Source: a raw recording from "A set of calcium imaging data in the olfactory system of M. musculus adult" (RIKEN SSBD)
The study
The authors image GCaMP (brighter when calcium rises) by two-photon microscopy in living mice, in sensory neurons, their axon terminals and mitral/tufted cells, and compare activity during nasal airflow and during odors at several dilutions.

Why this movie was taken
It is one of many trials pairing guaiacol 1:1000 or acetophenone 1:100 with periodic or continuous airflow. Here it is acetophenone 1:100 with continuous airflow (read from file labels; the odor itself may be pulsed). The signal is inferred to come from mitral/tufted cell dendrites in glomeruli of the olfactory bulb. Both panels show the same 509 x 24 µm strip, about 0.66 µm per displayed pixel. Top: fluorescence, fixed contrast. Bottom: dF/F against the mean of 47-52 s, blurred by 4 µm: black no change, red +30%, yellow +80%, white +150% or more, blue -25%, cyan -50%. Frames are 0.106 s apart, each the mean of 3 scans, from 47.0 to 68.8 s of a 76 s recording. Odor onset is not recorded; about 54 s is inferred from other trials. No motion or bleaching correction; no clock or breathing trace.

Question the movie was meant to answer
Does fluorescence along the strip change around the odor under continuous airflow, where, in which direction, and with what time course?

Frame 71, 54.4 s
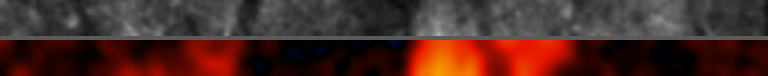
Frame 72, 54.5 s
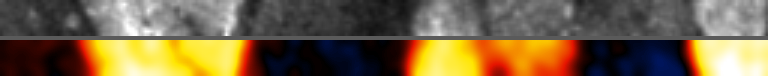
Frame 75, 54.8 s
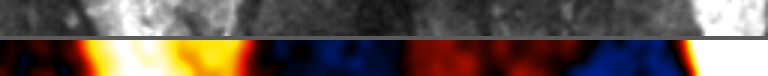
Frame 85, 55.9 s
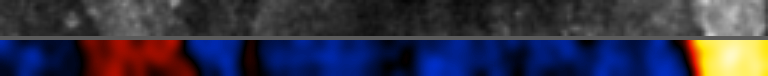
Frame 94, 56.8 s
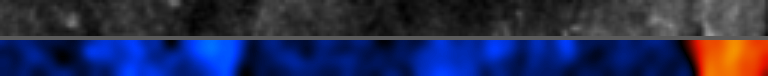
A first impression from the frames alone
First on, first off: the order in which tufts begin to respond is also the order in which they stop, and the earliest are not the strongest. Seen: at 54.4 s the pair leads (about +30-45%), the half beside the gap follows (about +20%), the half beside the bright spot is weaker, and the end region is near its mean. The pair is back near rest by about 55.0 s, the half beside the gap by 55.6 s, the half beside the bright spot by about 56.2 s and the end region only near 60.5 s. Peak strength rises roughly along the same order. Known: higher-affinity receptor input tends to start earlier, and strong stimulation can drive sensory neurons into depolarization block. Inference: the most sensitive glomeruli may be silenced soonest at 1:100, so a brief response would mean strong rather than weak receptor drive. Early feedback inhibition is the alternative.

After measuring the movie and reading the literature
First glomeruli to respond stop first
In one mouse, four patches of the olfactory bulb stopped responding to strong acetophenone in the order they had started in 2 of 2 steady-airflow trials, but in 3 of 3 trials with guaiacol the first to start kept responding almost to the end, so an early start does not by itself mean an early stop.

What is missing comes first. The reader's mechanism needs a dilution series of acetophenone and a recording of the sensory axon terminals in these glomeruli. Neither is available, so the cause, and the claim that the earliest glomeruli are the most sensitive, stay untested. One test that could be run, a second odor, came out against a general rule.

Seen: four responding units (the pair, the two halves of the long stretch, the end region) start and stop in the same order in 2 of 2 continuous-flow acetophenone trials, and partly in the one periodic trial. Starts span about 0.1 s, half-falls about 0.9 s. Both orders survive baseline noise in every draw in the two trials; in the periodic one in 42%. Four units in one field of one mouse allow p = 1/24 per trial and no claim about glomeruli at large.

Could the processing have made it? The movie averages three scans and smooths and clips the display. The stop order spans many frames and holds in unclipped pixels. A common start averaged over three scans did not give the pair's lead in the models tried. The finer steps between start times are interpolated and lie below one frame.

Guaiacol separates starting from stopping. In 3 of 3 trials the pair is again first and the end again last to start, yet the pair continues for 10-12 pulses and the end fades after three. The pair's first transient is about as brief for both odors; acetophenone removes the later pulses. So the pair's early stop is a failure to answer pulses 2 onward.

In the periodic acetophenone trial all four responding units lose the airflow rhythm for about 8 s after the apparent odor end, while three of three non-responders keep it. Loss of sensory drive is my preferred reading (about 50%), because inhibition from active neighbours should end with their activity. Points against it: every responder loses the rhythm, early or late; the pair keeps a small modulation during the odor; and one study attributes similar suppression in sensitive glomeruli to inhibition, not to adaptation (PMC11908152). Depolarization block in particular is weaker still: in PMC7198493 it was knockout neurons that fell silent.

Nearest known: PMC8059884 shows that higher concentration turns repeated transients into adapting ones, by glomerulus and odor. Left as new is the matched ranking, its breakdown with a second odor and the lost airflow rhythm, in one field. The likely source paper could not be opened and may plot these traces.

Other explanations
1. Inhibition within the bulb, local or presynaptic (about 30%). For: non-responders fall by about 0.05-0.17 during acetophenone; later, larger units rise as the pair falls; PMC11908152 attributes stronger non-monotonic suppression in sensitive glomeruli to inhibition. Against: the loss outlasts the odor when non-responders have rebounded, and in guaiacol the end unit is as large without silencing the pair. PMC12236928 reports early glomeruli suppressing later ones, the opposite direction.
2. Weak, low-affinity drive of the pair (about 10%). For: smaller peak than end. Against: first onset, deep lasting silence.
3. Fixed start latency per glomerulus, offset set separately by odor (about 50% as the reason for the onset order; compatible with the above). For: pair first and end last in nearly all draws for both odors. Against: gap-spot order swaps between odors.
4. Averaging, clipping or indicator kinetics (under 5%). In the common-start models tried, 3-scan averaging gives a first-to-second-frame ratio of at most 0.31 and 0.19 for the pair where 0.50 and 0.67 are seen; other rise shapes were not tried. Unclipped pixels keep the order.

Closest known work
Nearest opened: PMC8059884 (passages). Same: with rising concentration, glutamate onto mitral/tufted dendrites changes from repeated inhalation transients to highly adapting ones, glomerulus- and odor-specific; suppressed calcium nearly always goes with suppressed glutamate. Left as new: the matched start and stop ranks for one odor, their breakdown for another, and the lost airflow rhythm after odor, in four units of one field; no such ranking was stated in the passages read.
PMC11908152 (passages opened): sensitive mitral/tufted glomeruli are more non-monotonic; explained by inhibition and stated not to be rapid adaptation, which is against my reading.
PMC7198493 (passages opened): OMP-lacking sensory neurons silenced by sustained depolarization, also to mechanical stimuli; normal (Het) neurons were not silenced in those assays, which is against block as the default.
PMC12236928 (passages opened): early glomeruli larger, later ones suppressed; here the last starter is largest.
PMC4672005 (passages opened): abrupt change after the first sniff.
PMC6397951 (passages opened): glomerulus-specific onset latencies and differing decline.
PMC8474650 (passages opened): bulb itself contributes to adaptation (title), which supports the rival.
PMC9352350 (passages opened): glomerular sensitivity maps; no on/off ranking in those passages.
PMC6666444 (Lecoq 2009, peripheral adaptation at high concentration): tried, not available.

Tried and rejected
Amplitude as sole cause of duration: rejected by pair and gap (similar peaks, widths 0.26 and 0.60 s). Clipping: order unchanged in unclipped pixels. Averaging of a common start: not reproduced in the models tried. Column-level correlation (rho 0.91 and 0.85): not used, since columns in one glomerulus are not independent. A rule for both odors: rejected by guaiacol, 3 of 3. Not runnable: dilution series, raw 35 ms scans, terminal imaging.

